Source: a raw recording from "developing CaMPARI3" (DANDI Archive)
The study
CaMPARI is a fluorescent calcium sensor that violet light converts permanently from green to red while calcium is high, marking active neurons. It also dims reversibly when it binds calcium, the opposite sign to GCaMP. To develop CaMPARI3, CaMPARI1 and candidate variants were expressed in mice with viral vectors and compared by two-photon imaging of living visual cortex.

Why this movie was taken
It is one of many recordings for comparing variants. Living mouse phpV10-4 (P60, sex not recorded) expresses CaMPARI1 variant 10 from a retro-orbitally injected PHP.N-capsid virus. Two-photon imaging at 950 nm, about 160 µm deep, during visual stimulation of unstored type and timing. Left: fluorescence, darker when calcium rises. Right: same area, the fall below each pixel's 85th percentile in the clip, in noise units (1 black, 10 white). The clip runs 0 to 59.6 s: 150 frames, 0.4 s apart, each averaging 12 raw frames (1-1800 of 9640), smoothed in time and space. It is a 172x172 px crop of a 512x512 field, enlarged 2-fold; scale not recorded. Crop and excerpt were placed using the authors' traces to include their clearest local dip, so not a random sample. Motion and bleaching are uncorrected; movement, bleaching, stray light, vessel shadows and noise mottle can appear on the right.

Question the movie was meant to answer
Does the sensor's fluorescence change during visual stimulation and, if so, where, when and for how long?

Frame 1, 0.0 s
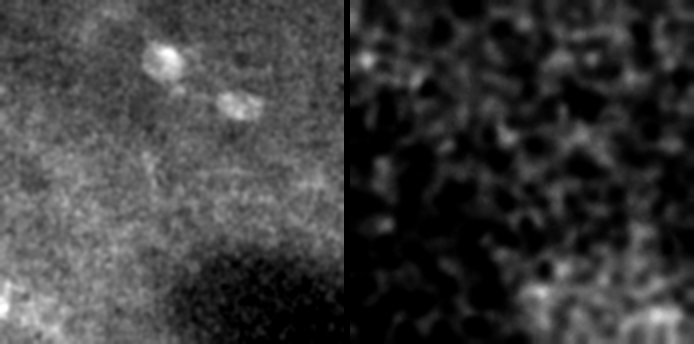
This is the living visual cortex of an adult mouse, probably upper layer 2/3 at this depth, where neurons turn visual input into spikes. Each spike opens voltage-gated calcium channels, and calcium rises within milliseconds, then is pumped out or buffered over hundreds of milliseconds. Here the neurons carry CaMPARI1 variant 10, which is bright at low calcium and dims reversibly when calcium binds, so firing should appear as a cell going dark, then recovering. The experiment asks whether visual stimulation drives such dips strongly enough to see.

Two whole cell bodies, probably neurons, stand out because they hold far more sensor than their surroundings; a third sensor-rich structure is cut off at the corner of the field, too incomplete to identify. The diffuse glow around them is neuropil, the mesh of dendrites and axons, with a few faint, thin processes resolved in it. The large dark area is probably a blood vessel or its shadow, since blood contains no sensor.

At the start, both cells are bright and neither shows a cell-shaped drop in the dip map, so their calcium is probably near its resting level for this clip. The strongest dip signal covers the presumed vessel, where there is little sensor to report calcium; stray light or movement explains it better than neural activity.

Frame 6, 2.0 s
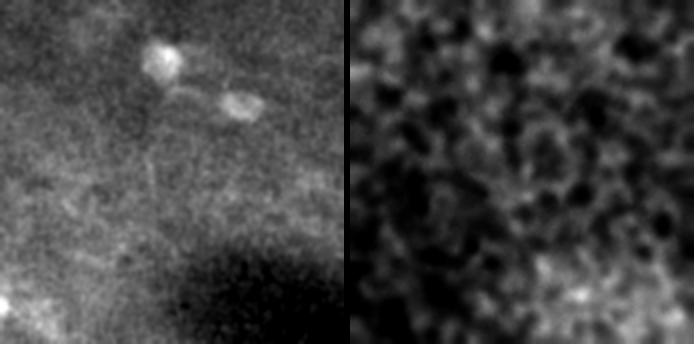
Neither cell body has fired strongly enough to register: both stay bright over these two seconds, and the dip map remains dark where they lie. Their calcium is therefore probably still near its resting level, although a single spike could pass unseen, since a brief, small dimming would be diluted by the averaging and smoothing.

What changes is which part of the cells is in view. A thin process arching from the brighter cell toward its neighbour becomes clearer, and both cells shift slightly in outline and position. A neurite cannot grow this fast; more likely the brain moved a little with breathing, pulse or posture, bringing a slightly different plane into focus. Whether the process joins the two cells cannot be told.

The neuropil's dip signal becomes slightly more widespread, but as mottle without a cell or dendrite outline. Weak, scattered calcium entry is possible, but the same shift or bleaching could produce it.

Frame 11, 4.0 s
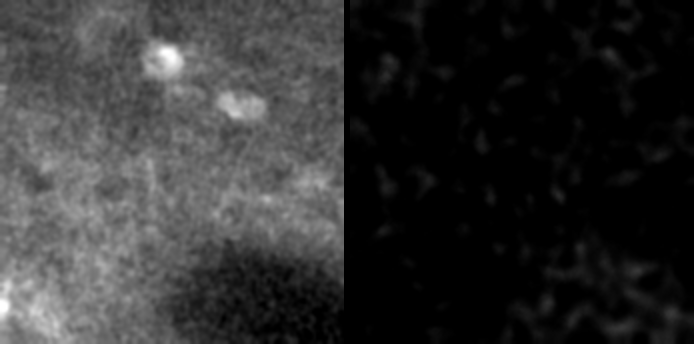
The cells give no sign of firing, and the main change is probably not neural. Both bright cell bodies stay bright, with no dip of their own. Between about 3.2 and 4.0 s, fastest at the end, the dip signal fades almost everywhere, including over the presumed vessel. If calcium were falling in the neuropil, CaMPARI1 would brighten there, but not in blood, which carries no sensor. A rise shared by tissue and vessel is better explained by added light reaching the detector, perhaps from the stimulus screen, though the stimulus timing is unknown. This weakens the earlier suggestion that the neuropil mottle was weak calcium entry, without ruling out a small calcium change underneath.

The tissue also probably keeps shifting in depth: the arched process between the cells fades, the straight one below reappears, and a faint rounded outline, possibly a weakly expressing cell body, becomes clearer beside the brighter cell.

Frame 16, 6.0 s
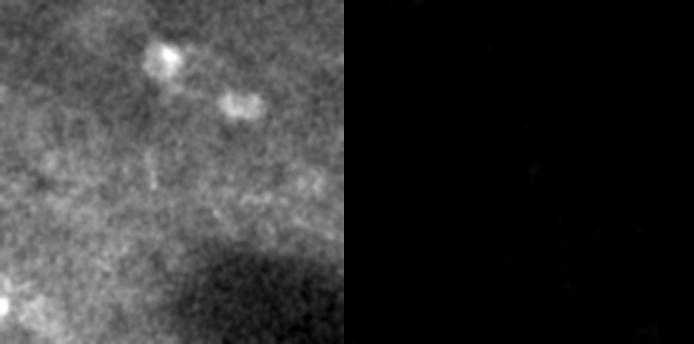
Neither cell body shows a calcium rise. Both stay bright, and the dip map is almost empty from 4.4 s on, so their calcium probably remains near its lowest level for this clip. The neuropil likewise gives no dip, so its many axons and dendrites show no detectable shared calcium entry.

The higher signal over the presumed vessel persists as well as that over the tissue. A lasting step, rather than a flicker, fits the earlier idea of added light better than a brief movement, and such light could hide a small calcium-driven dimming. Whether a stimulus is on cannot be told.

The tissue probably continues to drift slightly in depth. A small dark spot in the neuropil, perhaps an unlabelled cell body or a capillary, gradually fills in, the straight process sharpens at its lower end, and the faint rounded outline beside the brighter cell blurs. These gradual, local changes without matching dips look like a change of plane, not firing.

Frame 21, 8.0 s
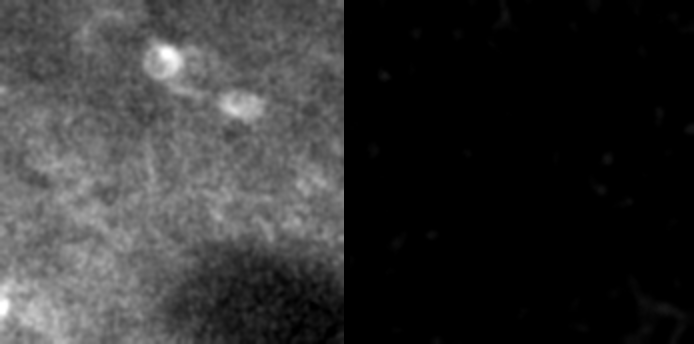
Neither cell body shows a calcium rise, but both now reveal more of their anatomy. The brighter cell gradually becomes a ring around a dimmer centre, clearest at 8.0 s, and its neighbour turns from a two-lobed patch into a smoother oval. CaMPARI carries a nuclear export signal, so the dim centre is probably the nucleus, cut by a new focal plane. Calcium-driven dimming there is less likely, because the dip map shows nothing over the cell.

The arched process returns from about 6.8 s, the faint rounded outline beside the brighter cell sharpens again, and a small dark spot opens in the neuropil. Because structures that had faded come back, the tissue is probably moving back and forth in depth rather than drifting steadily, as my last note implied.

Faint dip specks reappear by 8.0 s, scattered through the neuropil and over the presumed vessel. They outline no cell or dendrite, so noise, movement or slightly less added light explains them better than firing.

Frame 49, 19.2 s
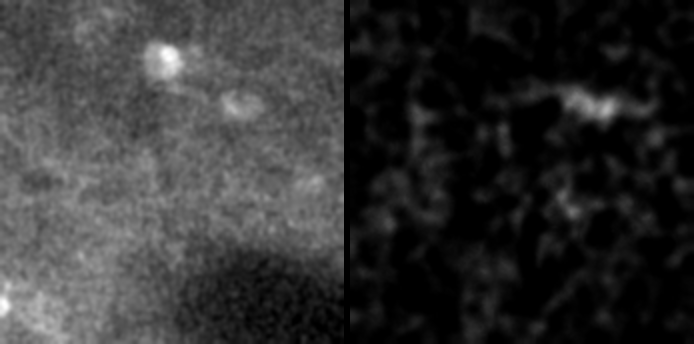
The oval cell probably undergoes a calcium rise, the first convincing neural event in this clip. It stays bright with no dip of its own until about 17 s, then dims from about 17.6 s, losing about a third of its brightness above the surrounding neuropil by 19.2 s, when a dip band covers it and continues faintly along the process toward its brighter neighbour. A neuron firing a burst would behave this way: spikes open calcium channels in the soma and spread back into dendrites, and CaMPARI1 dims as it binds the calcium. The brighter cell shows no comparable dip, so the change is selective.

The dip along the process is weaker evidence for dendritic calcium. The process is faintest near 18 s, before the cell is darkest, and it also faded near 12 s while the oval cell stayed bright, so it may simply be moving through the focal plane.

The neuropil dims in patches from about 17 s, falling by roughly 8% relative to the presumed vessel, which itself shows less dip than at the start. Shared synaptic and dendritic calcium entry is possible, and loss of stray light alone fits less well. A similar neuropil fall at 8 to 10 s came without any dip in the oval cell, however, so a focal shift could explain both.

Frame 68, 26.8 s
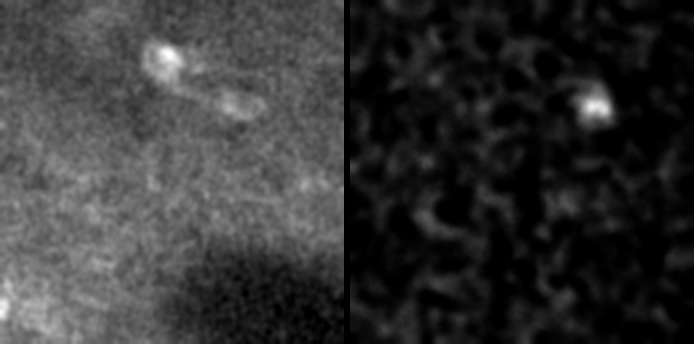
The oval cell stays partly dimmed and dims again, so its calcium is probably either held up by repeated firing or raised by more than one burst. Its dip shrinks until about 21.6 s without disappearing, returns by 23.2 s, eases slightly near 25.6 s, and is strongest in the dip map at 26.8 s. Meanwhile the brighter cell shows no matching dip, so the effect remains selective. Calcium from one brief burst should be cleared well within these seven seconds, but the sensor lags: in cultured neurons, a CaMPARI fusion at presynaptic terminals took 3 to 15 s to recover after stimulation [PMC7235013]. Slow release could therefore join separate bursts, although it cannot by itself produce the renewed dimming.

Movement remains an alternative, but a weaker one. At 26.8 s the oval cell is a rim around a dim centre, as a plane through its sensor-poor nucleus would be. Yet the rim has dimmed too, and the whole cell keeps much the same internal pattern at about two thirds of its earlier brightness, as expected if calcium dims the sensor throughout the soma. The process between the cells is clear at 23.2 s while the oval cell dips, so the two do not simply leave the focal plane together; it seems to meet the brighter cell, but whose it is cannot be told.

The neuropil dip nearly vanishes by 21.6 s, then returns as mottle, including faintly over the presumed vessel, so shared calcium entry is not established.

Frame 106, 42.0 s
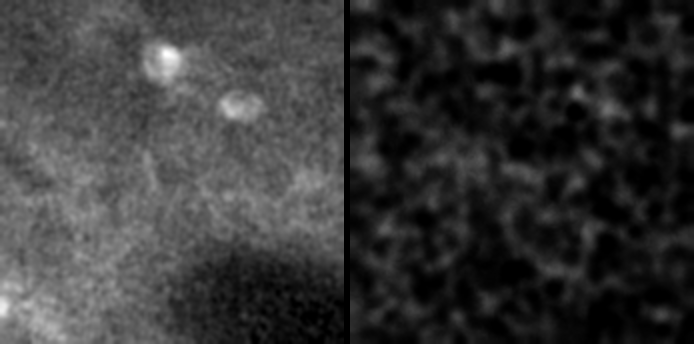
The oval cell recovers most of its brightness quickly, then stalls short of its earlier level, so its calcium or its calcium-bound sensor probably lingers. The strong dip ends between about 27.2 and 29.6 s, when the cell climbs from about 65% to 85% of its pre-dip brightness above the surrounding neuropil. Pumps and exchangers would remove calcium after firing stops, and CaMPARI1 would brighten as it releases it. This reversal argues against bleaching or violet-driven conversion as the cause of the dip.

The cell does not then return fully. Weak dips over it near 35 and 38 s, the second to about 75%, stand above the surrounding mottle, and at 42.0 s it is a bright, compact oval at only about 83%. Small further bursts are the likeliest reason for the renewed dips; slow calcium release by the sensor could add to the tail. The brighter cell and the neuropil have themselves faded by roughly 5 to 8%, which fits slow bleaching, so only part of the oval cell's shortfall is its own.

Movement is less convincing as the whole explanation. By 40.8 s the process between the cells is clear again, yet the oval cell shows only a weak dip. The planes need not match exactly, so a focal contribution remains possible.

The brighter cell has no comparable dip. The neuropil mottle spreads again by 42.0 s, faintly over the presumed vessel too, so it still gives no clear evidence of shared calcium entry.

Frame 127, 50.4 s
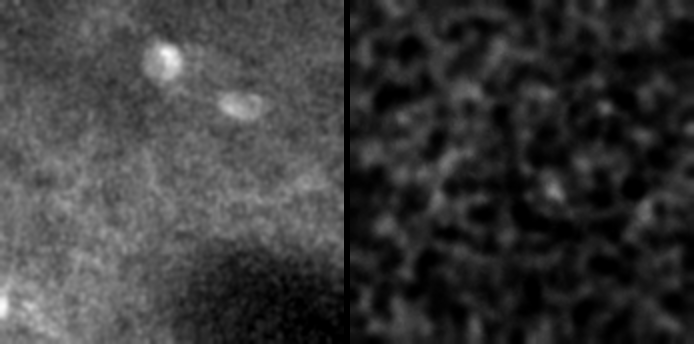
The oval cell probably completes most of its return to low calcium, with no second burst like the one near 27 s. A weak residual dip still covers it until about 44 s, then sinks into the surrounding mottle by about 46 s, and from 45 to 50 s the cell holds near 88% of its pre-dip brightness. The brighter cell has also slipped, to about 94%, and the neuropil to a similar level, so part of what is missing is shared fading, probably bleaching, rather than calcium.

The brighter cell stays bright overall; a speck over its brightest part at 43.2 s is the strongest in the field at that moment but is gone by 44.8 s. It covers only part of the soma, so movement or noise is likelier than firing. Sparse firing is typical of upper-layer cortical neurons in other work, but without stimulus times this silence cannot be called a failure to respond.

The process between the cells is visible at 44.8 and 46.4 s with little or no dip in the oval cell, which again weakens movement as the sole cause of its earlier dimming.

The neuropil mottle fades from 44.8 to 47.6 s, then returns by 48.8 s. The presumed vessel follows the same course, so changing stray light, possibly from the stimulus screen, explains this better than shared calcium entry. A smaller neuropil response could still be hidden beneath it.

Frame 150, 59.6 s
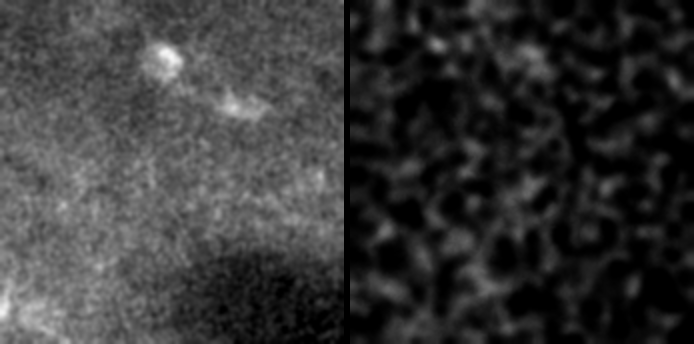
The oval cell gives no clear sign of firing again: it stays bright through 58.0 s with no dip above the surrounding mottle, and by about 56 to 59 s its brightness above the neuropil is back near its pre-dip level. At 59.6 s it becomes thinner and uneven, but the dip map still shows nothing over it. A new focal plane or extra noise in the last frame explains this better than calcium.

The brighter cell has a weak, intermittent dip over its brightest part at about 52 s and over the upper cell near 55 s, and at 59.6 s near the rim beside the bright part. It is now about 6 to 8% dimmer than before the oval cell's event, much as the neuropil is. Firing should dim the whole soma for a few seconds and then release it, so slow fading, probably bleaching, with slight movement is more likely; a small calcium rise is not excluded.

One neuropil patch below the brighter cell stays faintly dimmed from 50.4 to 55.2 s, even as the dip over the presumed vessel fades, and weakens by 56.4 s. Local synaptic calcium entry is possible, but the patch outlines no neurite and barely exceeds the mottle. The oval cell's earlier dimming, strongest between about 18 and 29 s, remains the only probable response here, and without stimulus times it cannot be tied to vision.

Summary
Visual cortical neurons fire when input depolarises them. Spikes admit calcium, CaMPARI1 variant 10 dims as it binds that calcium, and pumps and exchangers then restore the bright state. Two whole sensor-rich cell bodies, probably neurons, lie in fainter neuropil beside a presumed vessel. Both stayed bright without a convincing dip until about 17 s. A field-wide brightening at 3.2 to 4.4 s added nearly the same amount to vessel, neuropil and cells, so added light, or a shift in the detector's baseline, explains it better than falling calcium.

The oval cell then dimmed selectively from about 17.6 s, losing about a third of its brightness above the neuropil. The dip peaked near 19.6, 23 to 25 and 27 s and was mostly gone by 29 s. Repeated firing followed by calcium clearance is the likeliest reading. Recovery was incomplete at first: the cell stalled near 85%, dipped weakly again near 35 and 38 s, joined the surrounding mottle by about 46 s, and was near its pre-dip level at 56 to 59 s. The brighter cell never showed a comparable dip, fading only 6 to 8% in step with the neuropil, and the neuropil gave no secure shared response. Tissue movement in depth continued throughout.

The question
The movie answers this partly. Fluorescence does change: the oval cell dims strongly from about 18 to 29 s and recovers, quickly to about 85% and then slowly. The 19.2 and 26.8 s frames show the dip, and its reversal argues against bleaching or permanent conversion. Calcium is the probable cause. The rim and centre dimmed together while the cell kept much the same internal pattern, and the nearby process was clearest while the cell was darkest, so movement alone is unlikely, although a focal shift could contribute. Nothing links the event to vision without stimulus times. One cell in an excerpt chosen for its dip cannot show how often neurons respond.

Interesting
1. The oval cell's strong dip lasts about 11 s, with peaks roughly 4 s apart and a weak tail to about 45 s. Isolated dips in two other mice carrying this variant largely reversed within a few seconds, and a presynaptic CaMPARI fusion in cultured neurons recovered in 3 to 15 s [PMC7235013], so one brief burst is unlikely to explain the whole course. Repeated bursts could hold calcium up, perhaps paced by a stimulus, with slow sensor release merging them. Confidence is moderate that the dip is prolonged and low that it is rhythmic. Unsmoothed frames, stimulus times and simultaneous electrical recording would test this.

2. The dip at 19.2 s continues faintly along a process toward the brighter cell. It could mark calcium entry into a dendrite, but the process was faintest near 18 s, had recovered by 23 s while the cell was still dark, and faded as much at other times without a strong cell dip. Movement is the likelier cause, and whose process it is remains unclear. Motion-corrected volume imaging with a calcium-insensitive marker would trace the process and separate calcium from movement.

3. The brighter cell showed no comparable dip. It may be a differently tuned or quiet neuron, or high sensor expression may buffer its calcium; its dim centre at 8.0 s, probably the nucleus, gives no sign of a sensor-filled one. Confidence is moderate in the difference and low in its cause. Varied stimuli, cell-type labelling and comparison across expression levels would help.

